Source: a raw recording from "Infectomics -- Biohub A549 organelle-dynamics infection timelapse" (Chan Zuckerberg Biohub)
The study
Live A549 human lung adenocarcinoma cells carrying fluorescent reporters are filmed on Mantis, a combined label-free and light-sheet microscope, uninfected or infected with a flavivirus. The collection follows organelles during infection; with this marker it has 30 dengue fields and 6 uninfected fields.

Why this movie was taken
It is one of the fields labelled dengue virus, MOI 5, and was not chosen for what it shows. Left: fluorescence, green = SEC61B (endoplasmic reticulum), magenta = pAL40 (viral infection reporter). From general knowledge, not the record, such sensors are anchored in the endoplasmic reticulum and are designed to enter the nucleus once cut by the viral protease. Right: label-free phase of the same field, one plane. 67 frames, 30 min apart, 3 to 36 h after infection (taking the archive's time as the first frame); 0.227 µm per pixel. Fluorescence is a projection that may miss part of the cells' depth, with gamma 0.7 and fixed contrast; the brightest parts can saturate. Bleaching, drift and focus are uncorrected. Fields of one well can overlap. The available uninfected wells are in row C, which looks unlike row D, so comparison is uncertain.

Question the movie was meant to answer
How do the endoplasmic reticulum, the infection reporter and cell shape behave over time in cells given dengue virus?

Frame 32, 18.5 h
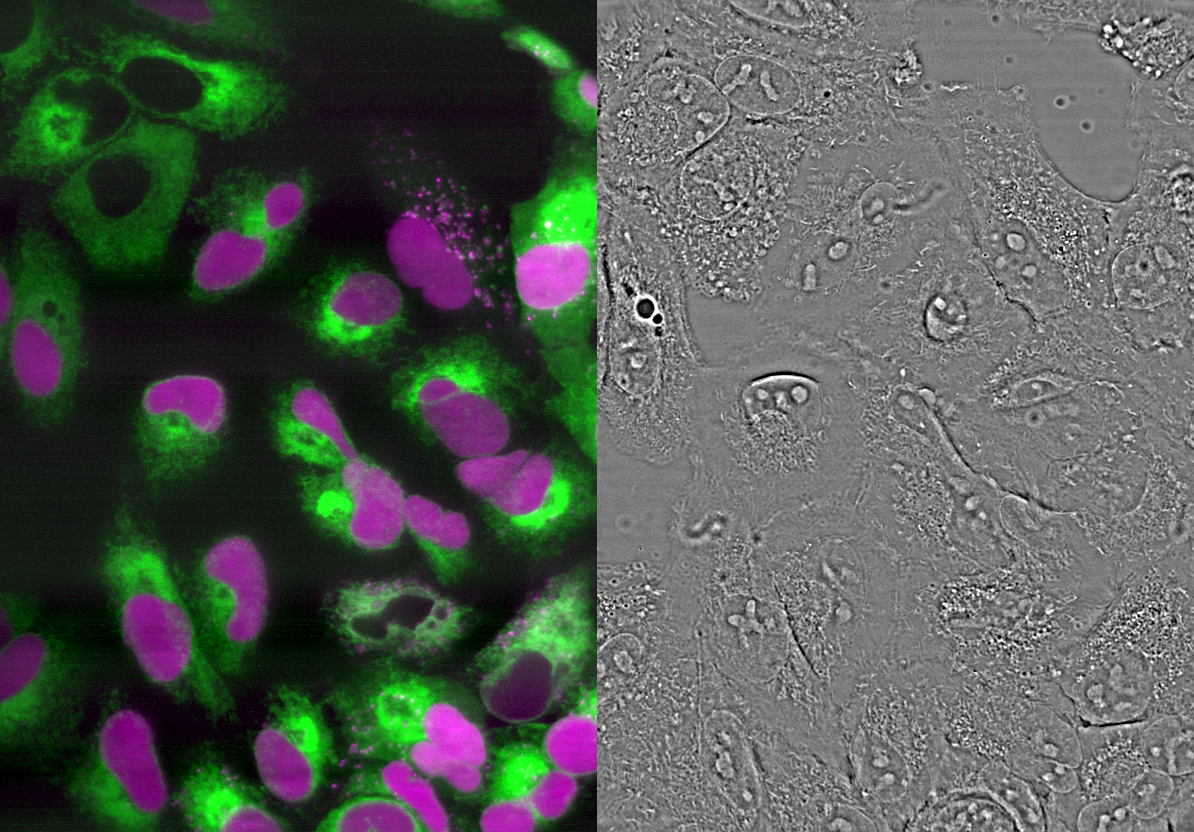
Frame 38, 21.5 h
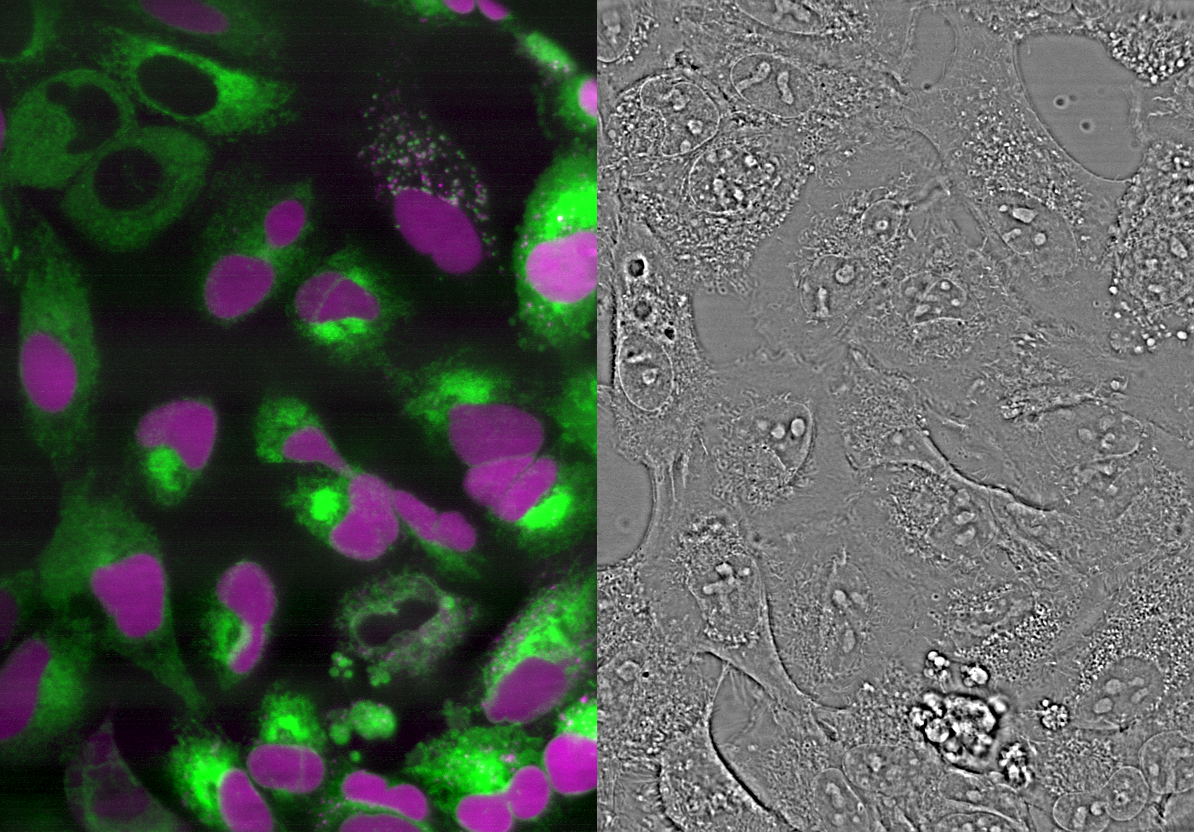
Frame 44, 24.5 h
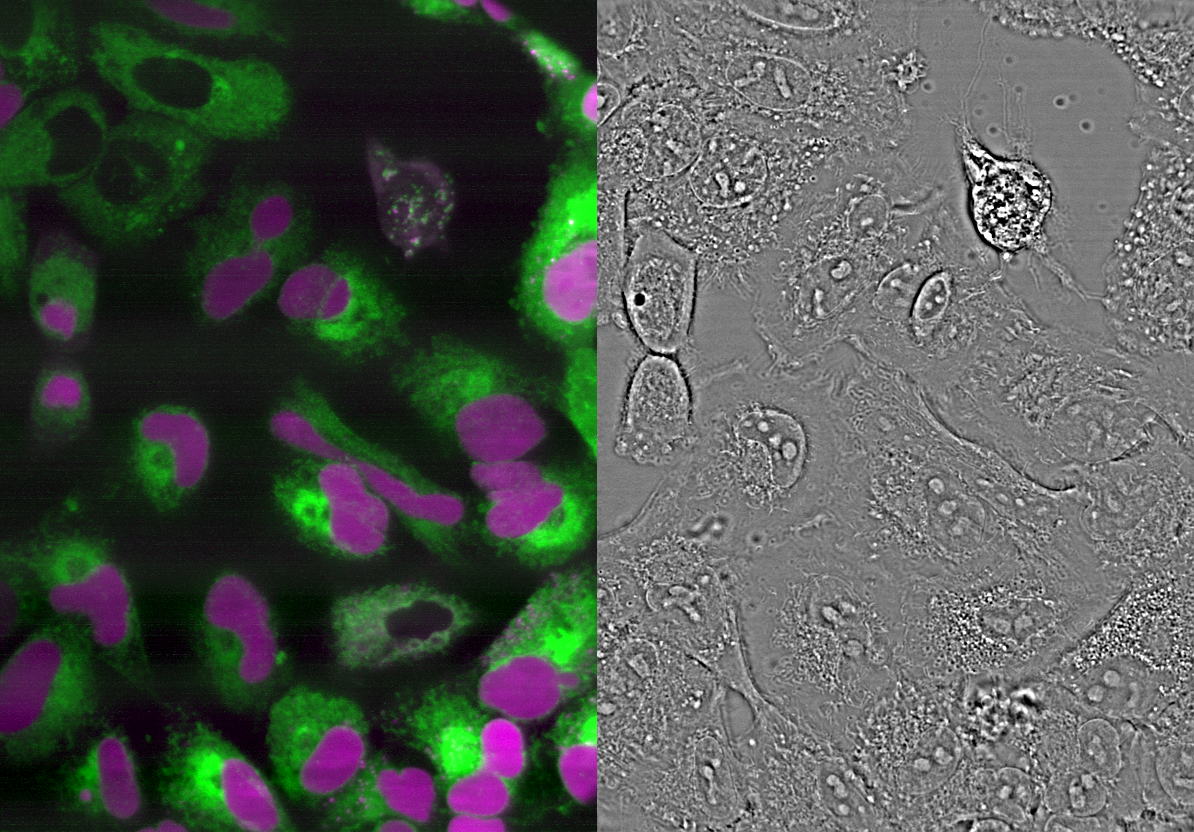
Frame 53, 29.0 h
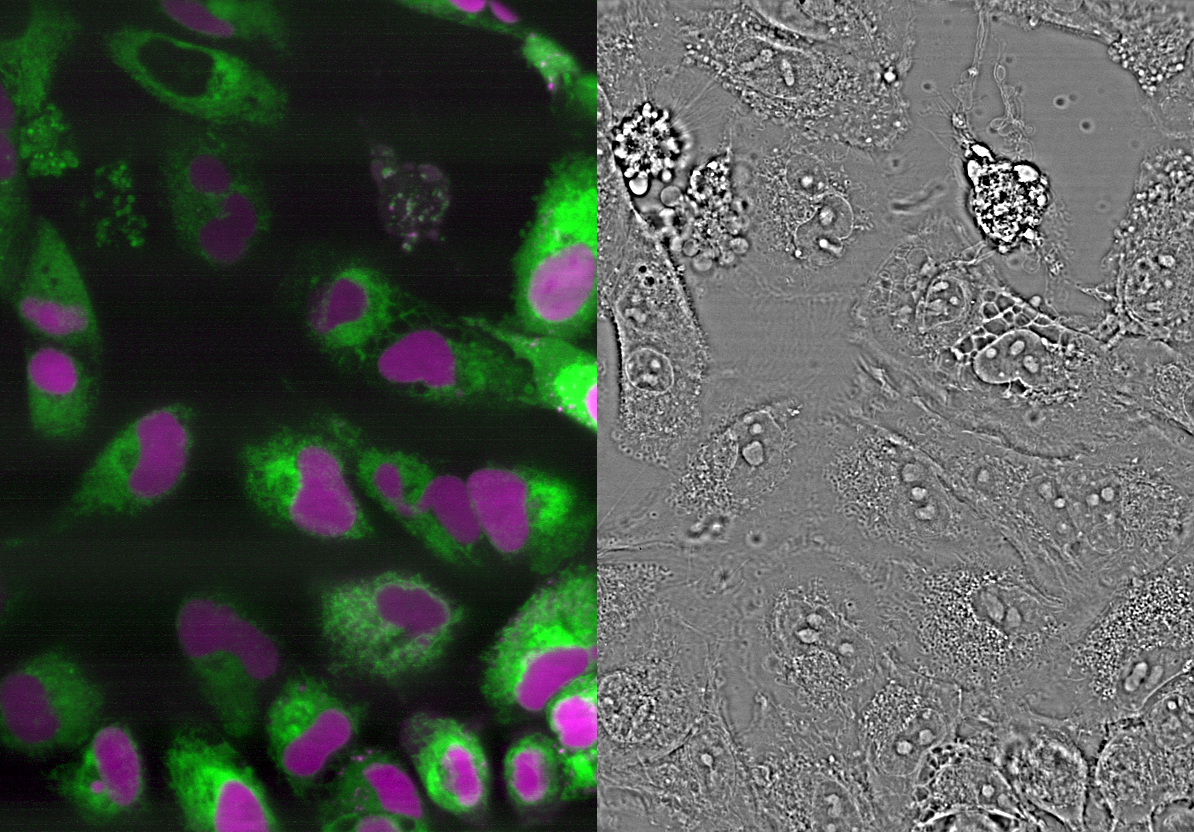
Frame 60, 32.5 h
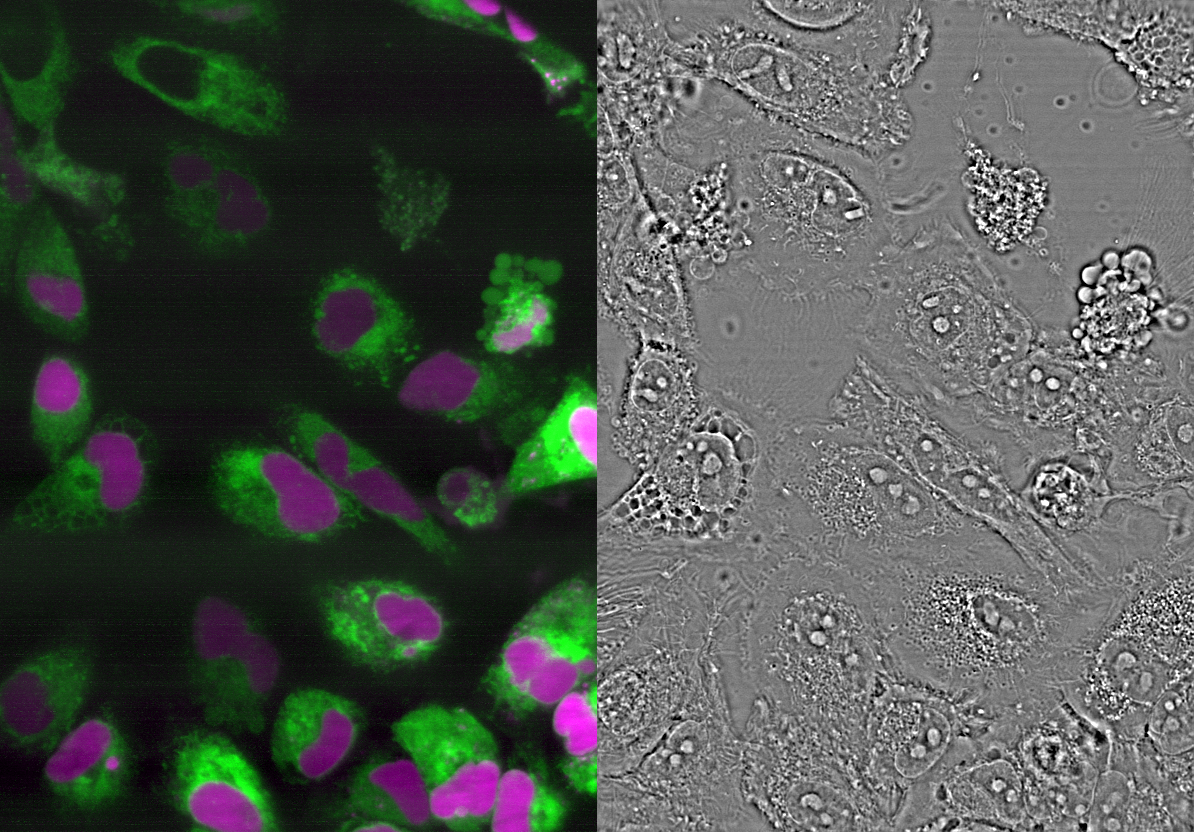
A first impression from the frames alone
A nucleus appears to drag a lobe behind it on a thin stalk and then reel it in. Seen: at 25.5 h two overlapping sensor-filled bodies lie here. By 26.5 h a compact bright body has moved away from a dim, blurred one. At 27.5 h a narrow sensor-filled tail ending in a bulb joins the main body toward the neighbour's nucleus. By 28 h only a dot remains, and the main nucleus looks larger at 28-29 h. Earlier notes do not describe this. Inference: crowding pinned one lobe while the cell moved off, and the lobe was pulled back through a constriction without losing its sensor. Shedding of a lobe, or sensor in a cytoplasmic tail, could look similar.

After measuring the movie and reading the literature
A nucleus empties one lobe into another
Over about three hours the nucleus of one cell given dengue virus appeared as a small bright part and a large dim part joined together, the dim part shrank to a tail and disappeared as the bright part grew, and one smooth oval remained.

The event is there, in one nucleus, and it is larger than the first reader described. In well D3 the daughter of an earlier division carries the infection sensor in its nucleus. At 24.5 h this is one broad nucleus of about 245 µm² beside a neighbour's. A crease appears at 25 h. At 25.5 h a compact bright part sits inside a ring of endoplasmic reticulum, while a much larger dim part lies outside it in thin lamella.

Over five frames the balance reverses. The bright part grows from 50 to 116 µm² and its sensor from 16 to 38 units; the dim part falls from 195 to 21 µm² and from 39 to 1.7 units. At 27.5 h it is a tapering tail with a bulb; at 28 h a faint edge; by 30 h the nucleus is one oval of about 205 µm². Phase shows one nucleolus in the bright part, then three. The reader's refutation test is not met.

Several measurements go against a clean transfer. The body gained 22 units while the lobe lost 37. The total fell 26% in one hour, against about 4% in the adjacent nucleus. Final area is smaller than the starting area. The images are projections that may miss depth and whose method is unknown, so integrated signal is not a true amount, and a thin or out-of-range lobe would look dim. That could produce part of the dimming and loss; it does not easily produce the matching changes in sensor, reticulum and phase. The unprojected stack, which would settle it, is not available. The reticulum rim could not be resolved on the tail.

The best reading, at about 75%, is one nucleus moving from flat lamella into the thick cell centre. The force, the constriction and the part played by crowding are untested. The dot at 28 h lies about 22 µm from the bulb's last place and need not be its remnant.

The exact form was in 0 of 4 other movies. Looser cases, lobed nuclei that became oval or bean-shaped, were 3 in infected D4 and 1 in D2, where the sensor stays outside nuclei, so infection is not shown to be needed. Three lobed nuclei in D3 and D4 did not recover while watched.

No source paper exists. Nuclear squeezing, rear release and rounding are known from pores (PMC6627020) and channels (PMC11574006); shaping by cell-boundary motion is argued in PMC8730821. This is one measured example of a known behaviour.

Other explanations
1. Second body belongs to another cell: about 4%. Against: no later nucleus or ER of its own; lobe loss accompanies body gain.
2. Sensor leak from a ruptured nucleus into a cytoplasmic tail: about 9%. For: total falls 26% at frames 46-48. Against: the lobe's outline is sharp and continuous with frame 44, body brightness rises (257 to 307), no diffuse cytoplasmic rise noticed.
3. Shedding of a large lobe: about 5%. For: area falls from 245 to 205 µm² and total from 57 to 43.5 between frames 44 and 55. Against: no detached piece of that size is seen. Loss of a fragment of about 1% (the dot) is not excluded.
4. Focus, tilt or the projection depth changing what is recorded of a nucleus that moved less than it seems: about 7%. It could make part of the dimming. Against as a full account: sensor, ER and phase change together across six frames.
5. Infection-specific softening or cytoskeletal caging: a cause, untested; the D2 case (1 nucleus, sensor outside nuclei) speaks against infection being needed.

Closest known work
Nearest: PMC6627020 (opened, passages read): HT1080 nuclei deform in pores, then the rear is released and the nucleus rounds up (recoil). Same: constriction followed by shape recovery. Differs: engineered pores or collagen, no virus. Left as new: only that a comparable sequence is seen in one A549 cell on a flat surface with no engineered pore, next to an ER boundary.
PMC11574006 (opened, passages): nuclei in 2 µm channels scored by trailing over total area; nucleoli fuse or split. Same: progressive transfer from trailing to advancing part. Differs: channel, breast cancer cells.
PMC8730821 (opened, passages): nuclear shape follows moving cell boundaries by viscous stress; hourglass shapes discussed. Same: shape change without a pore is expected. Differs: it argues against spontaneous relaxation.
PMC10766649 (opened, passages): Zika gathers actin, tubulin and vimentin round the nucleus through SUN2; nuclear lobes not described in the passages read.
PMC11647624 (abstract opening only): vimentin and lobed cancer nuclei. PMC9640912 (abstract opening only): live ER reporter in dengue infection.

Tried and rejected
ER brightness inside body and lobe as a rim test: overlapping, undecided. A fixed-window reference nucleus for bleaching failed because cells entered and left it ('left oval'); the adjacent nucleus was used instead, with a threshold bias. The first script failed on a missing module; a later loop stopped at frame 60, without effect on frames 42-58. Nuclear solidity in D versus C wells was not measured: touching nuclei and ER-only outlines make it unreliable. A full count of lobed nuclei per movie was not made.

